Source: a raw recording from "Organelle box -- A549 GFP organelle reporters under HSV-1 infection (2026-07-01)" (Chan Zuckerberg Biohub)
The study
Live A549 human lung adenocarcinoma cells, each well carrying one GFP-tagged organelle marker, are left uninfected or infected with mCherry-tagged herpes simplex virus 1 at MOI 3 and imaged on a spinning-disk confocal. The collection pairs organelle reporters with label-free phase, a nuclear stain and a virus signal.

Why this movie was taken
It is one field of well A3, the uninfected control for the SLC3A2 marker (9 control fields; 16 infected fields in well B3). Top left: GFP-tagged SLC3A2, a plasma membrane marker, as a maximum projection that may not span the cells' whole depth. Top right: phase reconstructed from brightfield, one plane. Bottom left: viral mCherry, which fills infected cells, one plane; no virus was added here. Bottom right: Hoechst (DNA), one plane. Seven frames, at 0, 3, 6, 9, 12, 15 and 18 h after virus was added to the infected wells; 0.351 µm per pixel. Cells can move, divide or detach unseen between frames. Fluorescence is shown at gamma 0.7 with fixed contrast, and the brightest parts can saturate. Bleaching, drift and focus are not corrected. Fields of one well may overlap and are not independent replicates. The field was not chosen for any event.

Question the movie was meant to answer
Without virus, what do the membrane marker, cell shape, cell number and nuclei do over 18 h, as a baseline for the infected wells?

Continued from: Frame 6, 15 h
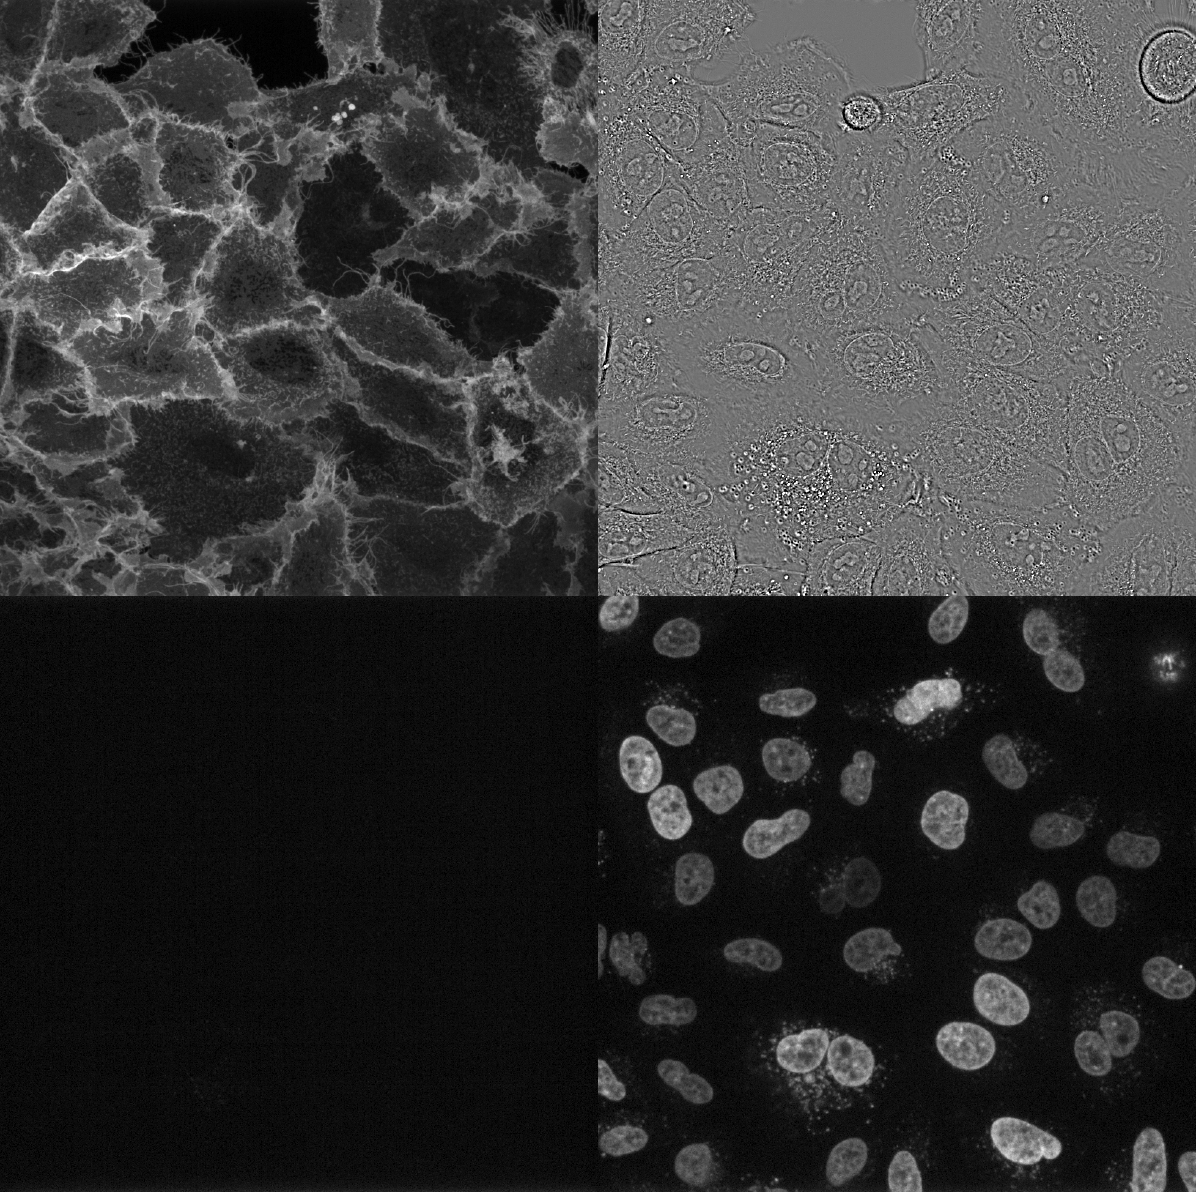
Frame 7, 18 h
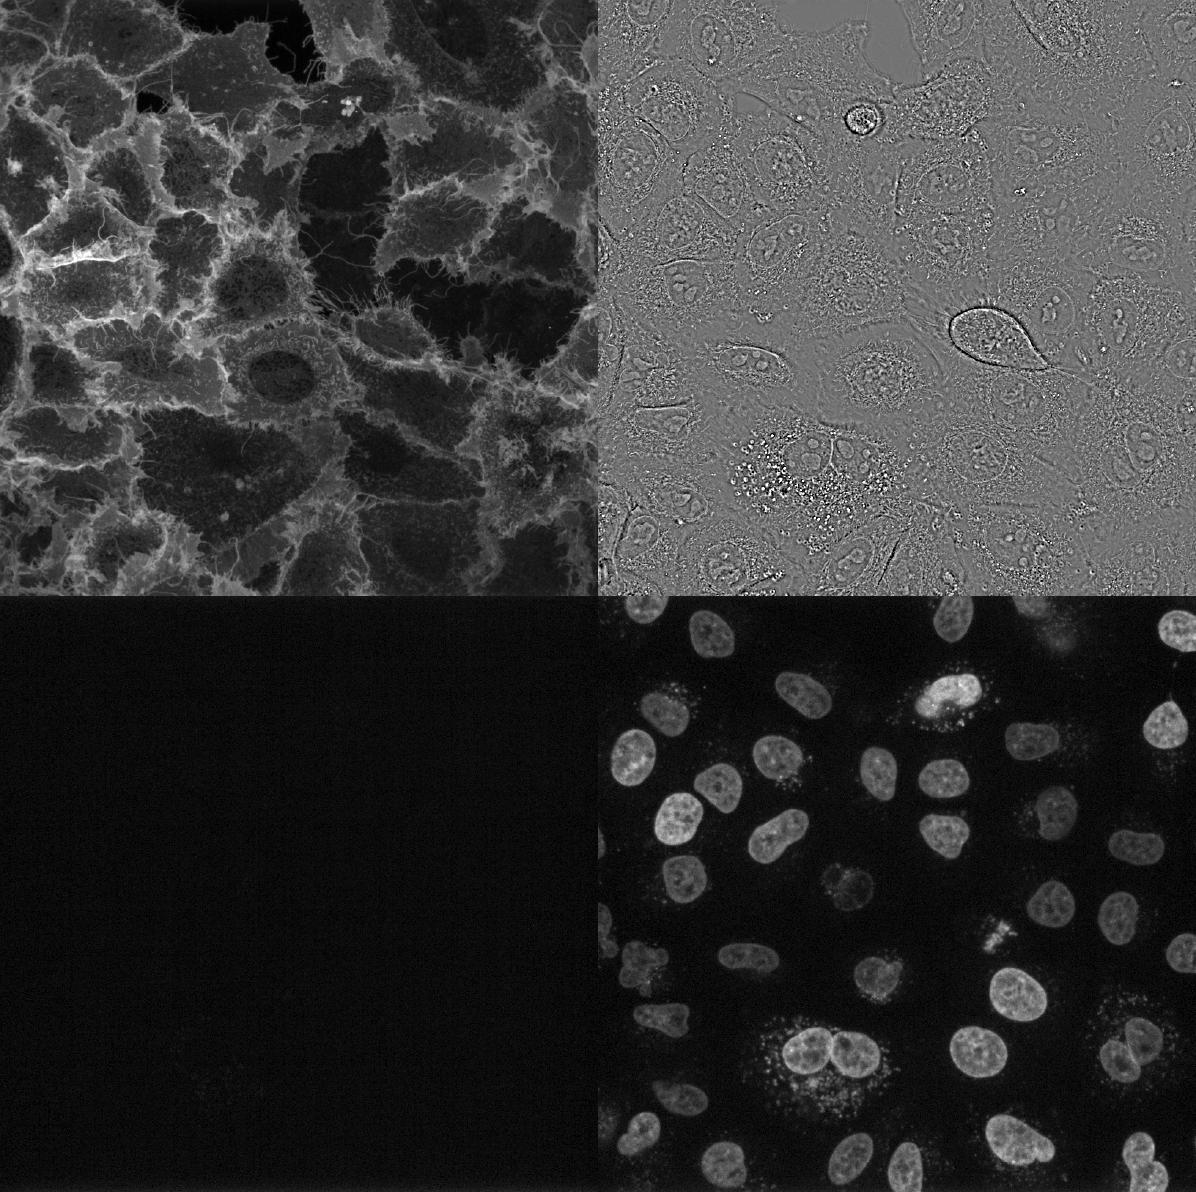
The upper-right mitotic cell has divided, confirming the mitosis reading at 15 h. Two interphase nuclei now flank the site; the lower is drawn to a point, with a thin Hoechst-positive thread reaching toward its sister. This is probably a chromatin bridge from incomplete chromosome separation, so uninfected cells can also misshape nuclei.

Another cell has entered mitosis at mid-right, replacing its oval nucleus with an irregular bar of condensed DNA, probably late prometaphase or metaphase seen edge-on. Its body has contracted into a teardrop with SLC3A2-positive retraction fibres, not yet a full sphere. Just above the centre, a large nucleus in an SLC3A2-poor cell has become two smaller ones, suggesting an unseen division.

Spreading cells have nearly closed the upper gap. The large cell remains binucleate and vesicle-rich, and the granular cell keeps its lobed nucleus. With mCherry still empty, the baseline is a proliferating, increasingly confluent sheet in which transient rounding and some abnormal nuclei occur without virus.

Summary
Uninfected A549 cells build and renew an epithelial sheet by combining migration, spreading and division. At 0 h the sheet was patchy. Cells then exchanged neighbours and extended lamellae, and the lower-left gap was largely covered by 12 h and closed by 15 h, while the upper gap had nearly closed by 18 h. Open substrate fell from about a fifth of the field to about 1%. One SLC3A2-poor cell migrated until 12 h, its nucleus moving 20–30 µm per 3 h from 3 h on, and had probably divided by 15 h.

Dividing cells condensed their chromosomes and drew in on SLC3A2-positive retraction fibres, then spread again; how far they rounded varied. One cell in prometaphase or early anaphase at 6 h stayed fairly flat and had become two interphase daughters by 9 h. A compact pair at 12 h was probably in telophase, a cell that rounded fully at 15 h had divided by 18 h, and another was in mitosis at 18 h. Other divisions, from the first 3 h on, are inferred from nuclei replaced by smaller, dimmer pairs.

SLC3A2 stayed mainly at borders, filopodia and ruffles throughout, although its level differed between cells and one granular, stressed cell held it in internal spots.

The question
The movie answers this clearly in kind and partly in amount. Without virus, SLC3A2 stays largely at the cell surface, cells spread and migrate, and retraction or rounding with chromatin condensation is usually mitotic and reversible (6 to 9 h, 15 to 18 h). Nuclei in view rise from roughly 35 at 0 h to 48 at 18 h by approximate count, edge nuclei included, through division but also probably cells entering at the edges. Another field of the same well likewise became more crowded, with mitotic figures, lobed nuclei and no mCherry. Most nuclei remain smooth ovals, yet lobed and paired nuclei persist. mCherry stays at background in all frames. One field at 3 h intervals cannot give division or death rates, and uncorrected bleaching and single-plane Hoechst limit brightness comparisons. It cannot show viral effects.

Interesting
1. A Hoechst thread links a pointed nucleus to its probable sister at 18 h. It could be a chromatin bridge from dicentric or unseparated chromosomes, and such bridges might produce some of the lobed nuclei; in HeLa cells bridges did give rise to micronuclei and nuclear buds [PMC2851613]. I am fairly confident of the thread, less of its cause. Imaging every few minutes with tagged histone and lamin, then centromere staining, would test it.

2. At least three cells, the large vesicle-rich one, another at lower right and a spread cell at upper right, kept two nuclei in one SLC3A2 outline while several mononucleate cells divided; one upper-right nucleus was out of focus at 18 h. They may be arrested after failed cytokinesis: in A549 cells, blocking cytokinesis stabilises p53 and induces a p21-dependent arrest [PMC5287111]. Such arrest is not universal [PMC554097], and they may just cycle slowly. This is tentative; p21 staining, a cell-cycle reporter and longer imaging would separate these.

3. The granular cell's internal SLC3A2 spots grew to a plateau at 6–12 h and had shrunk to about a third or less of their peak area by 18 h, while a rounded, vesicle-rich body stayed beside it. This could be stress-induced endocytosis or slow lysosomal clearance. Confidence in the location is moderate; EEA1 and LAMP1 colocalisation and surface pulse-labelling would test it.

